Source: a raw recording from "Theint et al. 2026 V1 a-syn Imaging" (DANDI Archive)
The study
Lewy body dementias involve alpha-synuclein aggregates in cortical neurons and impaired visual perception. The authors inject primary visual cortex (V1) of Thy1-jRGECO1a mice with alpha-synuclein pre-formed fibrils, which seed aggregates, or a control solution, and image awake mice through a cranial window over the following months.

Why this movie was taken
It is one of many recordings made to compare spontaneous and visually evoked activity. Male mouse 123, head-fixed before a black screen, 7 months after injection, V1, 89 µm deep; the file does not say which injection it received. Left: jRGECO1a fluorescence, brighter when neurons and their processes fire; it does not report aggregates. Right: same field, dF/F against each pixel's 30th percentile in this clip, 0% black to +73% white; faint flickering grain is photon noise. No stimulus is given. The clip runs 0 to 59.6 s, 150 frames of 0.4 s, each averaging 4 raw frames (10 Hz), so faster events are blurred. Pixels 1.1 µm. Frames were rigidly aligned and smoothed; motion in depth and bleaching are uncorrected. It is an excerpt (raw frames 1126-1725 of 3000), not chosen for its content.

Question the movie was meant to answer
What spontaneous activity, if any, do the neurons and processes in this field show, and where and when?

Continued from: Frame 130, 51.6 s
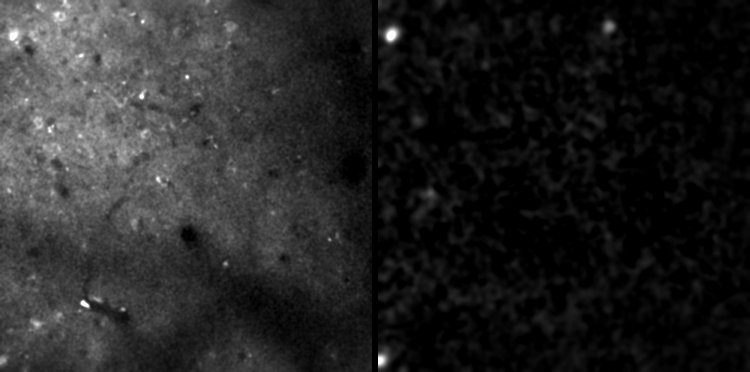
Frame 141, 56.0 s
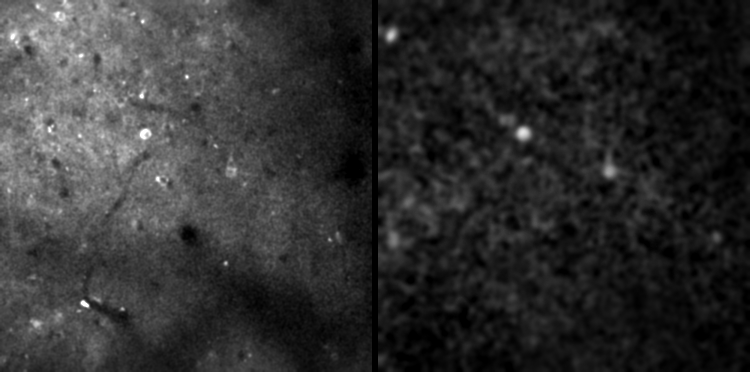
The network drops into another deep lull, then re-engages through separate cells before a broad, weak neuropil rise. At 52.0 s the lower-left and upper-left cells are still firing; at 52.4 to 52.8 s almost everything is below baseline, about 9-13% under its usual level, and only the lower-left cell keeps a clear trace. Neuropil recovers by 53.6 s without strong cell firing. At 54.4 s a ring-shaped cell beside the paired bright spots is intensely active, but it is near baseline by 55.2 s, fitting a short burst.

The upper-left and lower-left cells are active together again at 55.2 s. The upper-edge element bright with them is a different one, about 33 µm from the soma that joined at 51.2 s, which stays quiet. So the two corner cells recur as a pair, and their upper-edge partner changes. At 56.0 s only the upper-left cell of the pair stays bright.

The mid-field ring-shaped soma, by the end of the oblique vessel, switches on at 55.6 s and is strongly active at 56.0 s. Its ring was already visible but dim at 51.6 s, so spiking explains it better than motion into focus. A weaker triangular cell with a thin straight process, the pyramidal-like element of 14.8 s, was faint at 55.2 s and brightens too.

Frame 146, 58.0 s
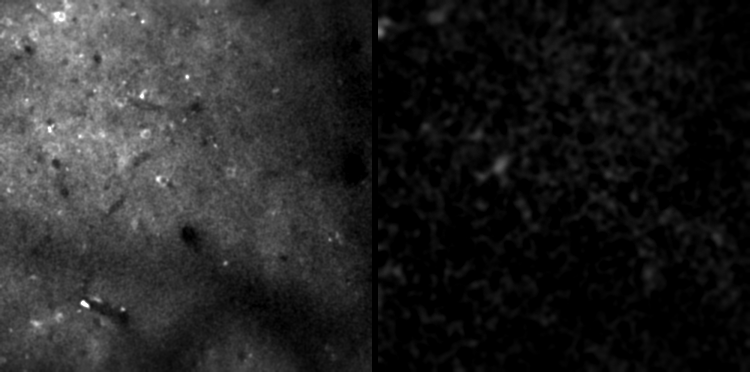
The broad activation at 56.0 s collapses, and weak firing passes among a few cells before the field quietens again. The mid-field soma by the oblique vessel dims stepwise through 56.8 s and is near baseline by 57.2 s. That is slower than the indicator alone would decay, so its firing probably tails off rather than stopping. Its dim ring is still visible at 58.0 s, which supports real spiking rather than motion into focus.

The pyramidal-like cell and its process instead vanish by 56.4 s, together with most of the neuropil signal, as expected if their brief input ended.

A cell beside the paired bright spots is weakly active at 56.8 to 57.2 s. Neuropil recovers at 57.2 s, and at 57.6 s the recurring branched element brightens moderately without its process, with a weaker element by the left bright cluster. By 58.0 s both are quiet, and a different short process, about 40 µm from the branched element, is raised in a nearly silent surround while an element at the left edge near the upper corner comes on. This suggests local dendritic depolarisation or spiking in one element after another.

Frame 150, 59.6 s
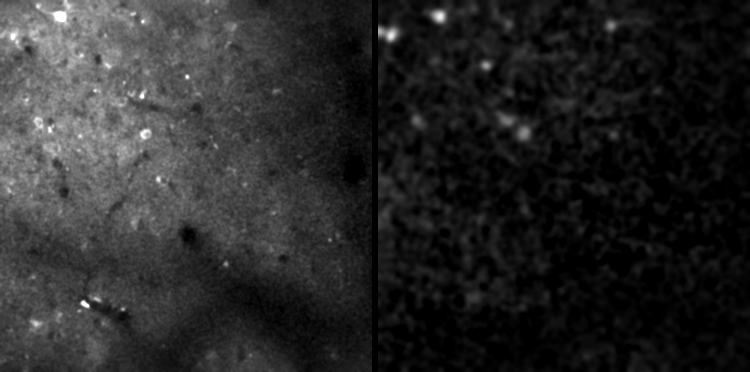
The network sinks into another lull, then recruits several cells at once as the clip ends. The short process is no longer prominent at 58.4 s, and it is lost by 58.8 s, as expected for calcium clearance. A cell at the left edge near the upper corner is active at 58.4 to 58.8 s and still faint at 59.2 s, when almost everything else is below baseline, though less deeply than at 52.8 s.

At 59.6 s that cell brightens again and its neighbour joins strongly: the upper-left cell that had fired with the lower-left one. A cell by the upper-left bright cluster, the mid-field ring-shaped soma, its close neighbour and a ring-shaped left-edge cell also light up. Neuropil rises only weakly, mostly on the left, which suggests common input driving a sparse subset to spike. The mid-field soma's ring was already dim at 58.0 s, favouring real firing; for the left-edge cell a small depth shift is not excluded.

The upper-edge soma joins weakly, so the upper-left and upper-edge pair is active once more, but the lower-left cell stays quiet. The upper-left cell therefore takes part with different partners at different times rather than in one fixed group.

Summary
This superficial V1 tissue combines small excitatory somata with a dense neuropil of dendrites and axons. jRGECO1a follows their calcium: spikes or dendritic depolarisation raise it, and clearance lowers it within about one frame.

Without a stimulus, the network alternated between weak field-wide rises (3.6, 8.0, 12.8, 16.4, 34.8, 38.0, 43.2 and 56.0 s, and a longer, stronger one from 24.0 to 27.2 s) and brief deep lulls (2.8, 7.2, 11.2, 18.8, 22.8-23.2, 35.6 and 52.4-52.8 s). The whole signal swung between about 13% below and 11% above its usual level, mostly for under a second. Inert bright spots did not follow these swings, which argues against laser power or blood absorption. Common input, perhaps linked to arousal or movement, is the likeliest cause; some motion in depth is not excluded.

A few cells also fired strong bursts on their own timing. The C-shaped cell was active from 24.4 to 26.8 s and more weakly at 38.4 s, the cell beside the round vessel twice between 31.2 and 32.8 s, and the branched element with its process at 27.2, 34.4-35.2 and 43.2 s. An upper-left cell fired repeatedly with two distant partners: an upper-edge soma (6.8, 8.0, 14.4-15.2, 46.4, 51.2-51.6 and 59.6 s) and a lower-left cell (44.4-47.2, 51.2-52.0 and 55.2-55.6 s). Most bursts ended within about one or two seconds; those outlasting the indicator's decay imply repeated spiking. Activity was sparse and recurrent, with no progressive build-up.

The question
The movie answers in large part. Spontaneous activity is clearly present: individual somata and short processes burst against quiet surroundings, especially at 31.2, 34.4, 39.2 and 51.2 s. The strongest bursts lie mostly in the upper and left parts of the field, where signal is also better than under the vessel shadow, so that bias may be optical. Weak neuropil rises recur at irregular intervals across the whole field, and are probably neural in the main. At 0.4 s per frame, neither single spikes nor the direction of spread along processes can be resolved. The injection is unknown, and one clip without a comparison says nothing about the effect of alpha-synuclein.

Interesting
1. Cells differ in how far they follow the shared signal. The element beyond the round vessel tracked it (correlation about 0.6), while the upper-left, lower-left and one corner cell hardly did (0.1-0.2). Their own inputs or excitability may partly escape the shared drive. I am moderately sure. Repeating this across all 3000 raw frames, with surrounding neuropil removed, pupil and running recorded, and depth tracked by an activity-independent fluorophore, would test it.

2. The upper-left cell's co-firing with each of its two partners, roughly 240 and 360 µm away, exceeded what time-shifted traces gave. All three were active together only around 46.4 and 51.2-51.6 s. They may belong to overlapping, temporary ensembles. My confidence is low to moderate, because the events are few and clustered in time. Shuffled-event statistics over the full recording and volumetric imaging would test it.

3. Very bright spots line the lower-left small vessel. The brightest is clipped by the display, so its apparent steadiness proves little; an unclipped one nearby varies only about 5%, whereas a third belongs to a cell that nearly doubled its brightness at 8.4 s. So at least one is part of a living, firing neuron; the others could be lysosomal indicator or autofluorescent perivascular cells. Spectral imaging, then staining the same tissue for lysosomal and macrophage markers, would identify them.

